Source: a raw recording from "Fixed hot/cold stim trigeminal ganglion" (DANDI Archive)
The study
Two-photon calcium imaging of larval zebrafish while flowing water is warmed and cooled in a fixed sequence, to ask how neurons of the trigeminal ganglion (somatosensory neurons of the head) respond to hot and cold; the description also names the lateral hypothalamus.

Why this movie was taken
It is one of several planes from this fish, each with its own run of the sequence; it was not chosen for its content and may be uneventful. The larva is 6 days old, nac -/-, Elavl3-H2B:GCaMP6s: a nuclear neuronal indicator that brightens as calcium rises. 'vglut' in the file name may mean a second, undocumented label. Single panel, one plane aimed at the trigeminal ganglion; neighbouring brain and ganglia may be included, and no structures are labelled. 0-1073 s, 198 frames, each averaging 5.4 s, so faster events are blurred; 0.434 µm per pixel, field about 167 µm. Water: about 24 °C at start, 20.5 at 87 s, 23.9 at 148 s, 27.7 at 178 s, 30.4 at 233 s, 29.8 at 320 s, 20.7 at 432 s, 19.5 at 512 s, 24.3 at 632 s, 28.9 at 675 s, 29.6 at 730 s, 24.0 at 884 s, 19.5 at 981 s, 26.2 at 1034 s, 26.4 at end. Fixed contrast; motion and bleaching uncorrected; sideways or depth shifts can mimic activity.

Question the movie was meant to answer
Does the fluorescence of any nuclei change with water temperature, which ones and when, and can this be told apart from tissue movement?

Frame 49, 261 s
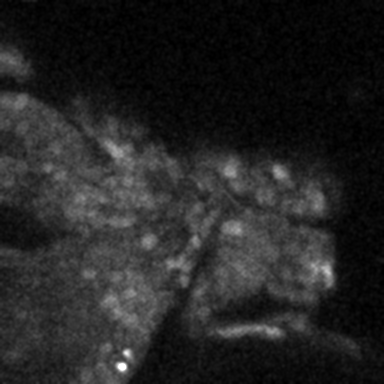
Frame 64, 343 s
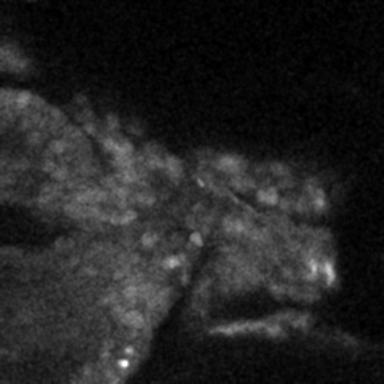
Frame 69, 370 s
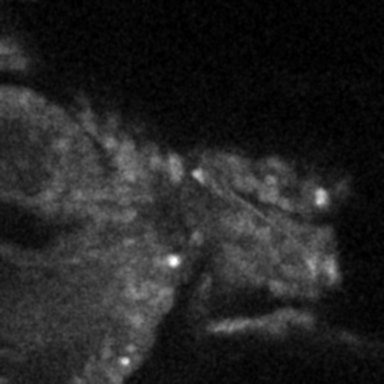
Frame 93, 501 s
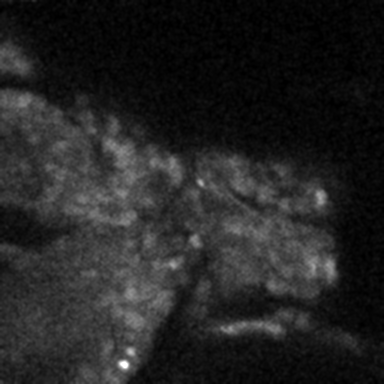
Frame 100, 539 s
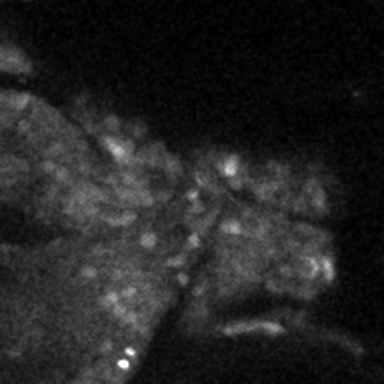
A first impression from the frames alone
Outer-group neurons fire in turn during the second cooling. Seen: at 398 s several separate outer-group nuclei and the margin nucleus are intensely bright. By 425 s those are dim and a different inner-margin nucleus is saturated, while the brain-edge body and tissue borders are nearly the same in both frames. The notes place the first responder at 381 s, near 25.4 °C. Inference: a stable-landmark handover between cells suggests staggered cold thresholds, different sensitivity to cooling rate, or different adaptation. The third cooling recruited far fewer cells, so history, cooling rate or spontaneous activity must also matter.

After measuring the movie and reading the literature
Nerve cells burst during cooling, without fixed order
While the water cooled, about eight nerve cells beside a larval fish's brain lit up in separate bursts, but the cells that could be compared did not repeat that order, and this movie alone cannot show that cooling, rather than irregular firing, caused it.

First, what counts against a strong claim. With frames matched for focal plane, this movie shows no excess of activity in cooling (ratio 1.02, p 0.46; 6 of 13 cells more active, 5 less), and only 1 of 6 movies keeps a significant bias. A constant-temperature control, varied ramp rates and a movement record do not exist here, so cause is untested.

What is seen is sound. In the second cooling 8 of 13 active outer-group cells have onsets. A brain-end pair leads at frames 66-71, three nuclei start together at frame 72, an inner-margin cell follows at frame 77 and another at about frame 83, each burst lasting up to about 30 s. Landmarks barely move: 0.5 px or less, with correlations of 0.92-0.95 across the handover. Bright and dim cells sit side by side. This is calcium activity rather than focus, and averaging 5.4 s per frame could not make it, though it hides finer order.

If each cell had its own cold threshold, the order should return. Between the second and third coolings it correlates 0.00, but only four cells can be compared; between the first and second it is 0.50, also four cells. In the next plane's run, seven matched cells give -0.11, or 0.47 without the one that moved from last to first; neither is significant. One cell starts anywhere from 20 to 30 °C, and 21 onsets fall in flat temperature against 26 in cooling. Another fish gives a suggestive repeat by half-maximum (0.74, nine cells) but not by threshold (0.32), so ordered recruitment may exist elsewhere.

Cooling sensitivity itself is likely in this kind of ganglion: in rec_16127503 the bias survives plane matching (21 of 35 cells more active, 3 less), and in rec_16127480 the same cells brighten in all three coolings by eye, although counted over all 17 cells the bias there is not significant. For the present fish it remains plausible, not shown.

The best account, inferred, is irregular bursting of sensory neurons that cooling probably encourages in some cells. The nearest paper opened, PMC10423815, already reports strong spontaneous trigeminal peaks in larval zebrafish; adapting cooling responses are known in mouse spinal cells (PMC8374708). No paper for this dataset was found; the record states only the aim.

What is left is small: two nuclei 26 µm apart overlap in 3 of 5 bursts here and 2 of 3 in the second run (counting those of the outer cell), picked after inspection and in one fish. Repeated identical ramps with constant-temperature controls and a tail-movement record would settle both questions.

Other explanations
1. Fixed staggered cold thresholds (about 10% in this fish). Against: order between coolings 1-2 rho 0.50 (n=4), 2-3 rho 0.00 (n=4), 1-3 rho 0.50 (n=3), all non-significant and low-powered; across runs rho -0.11 (n=7), or 0.47, p 0.35 without one cell. For: in rec_16127480 half-maximum order in coolings 2-3 gives rho 0.74 (p 0.02, n=9), but threshold onset 0.32 (p 0.20); rec_16127503 0.63 (p 0.05) but threshold -0.01; rec_16127469 0.16 (p 0.74) but threshold 0.58 (p 0.053). Metric-dependent, uncorrected.
2. Cooling-rate sensitivity with adaptation (about 15% as main account). For: several cells in rec_16127480 start near 28 °C soon after the fall begins and fade by the trough. Untested: rate, temperature and history are confounded in a fixed protocol.
3. Spontaneous or movement-linked bursts only, with no cooling effect in this fish (about 13%). For: flat-temperature events; plane-matched cooling bias absent in main. Against: dense cooling-2 bursting recurs in a second plane of this fish and in two other fish.
4. Depth or sideways shift creating the handover itself (about 2%). Against: stable landmarks, neighbouring cells changing in opposite directions, abrupt single-nucleus steps.

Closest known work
PMC10423815 (opened at keyword passages), the nearest: larval zebrafish trigeminal and anterior lateral line GCaMP6s imaging. Same: strong spontaneous calcium peaks in trigeminal neurons in most recordings, source unknown. Differs: no temperature stimulus in the passages read; its trigeminal neurons did not respond to water jets. Left as new here: only the timing of such bursts under a temperature protocol, and one co-firing pair.
PMC8374708 (opened at keyword passages): mouse spinal lamina I cells respond to innocuous cooling, adapt in seconds, mostly with thresholds 22-27 °C. Differs: second-order neurons, mouse.
PMC12151342 (opened by keyword): larval zebrafish temperature processing; no relevant passage under trigeminal or cooling, and only a reference under cold.
PMC7352406 (not opened; listing only): mammalian TRPM8 trigeminal cold neurons.

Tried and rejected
Rejected: focus or sideways shift as the cause of the frame 71-83 handover; splicing (no odd frame differences). Not supported: reproducible order in this fish; cooling bias in main after plane matching. Could not be run: constant-temperature control, varied ramp rate, movement record, cell-type marker. Averaging 13 raw frames (5.4 s) cannot create a 20-30 s burst, but hides order within 5.4 s, so the apparent simultaneity of three cells at frame 72 is only to that precision; smoothing of 1.2 px and fixed contrast clip peaks but cannot move onsets between cells. A single optical plane misses cells leaving focus. Cross-plane matching allowed up to 5 px between planes correlating 0.82-0.84 at cooling 2, so some matches may be neighbours.

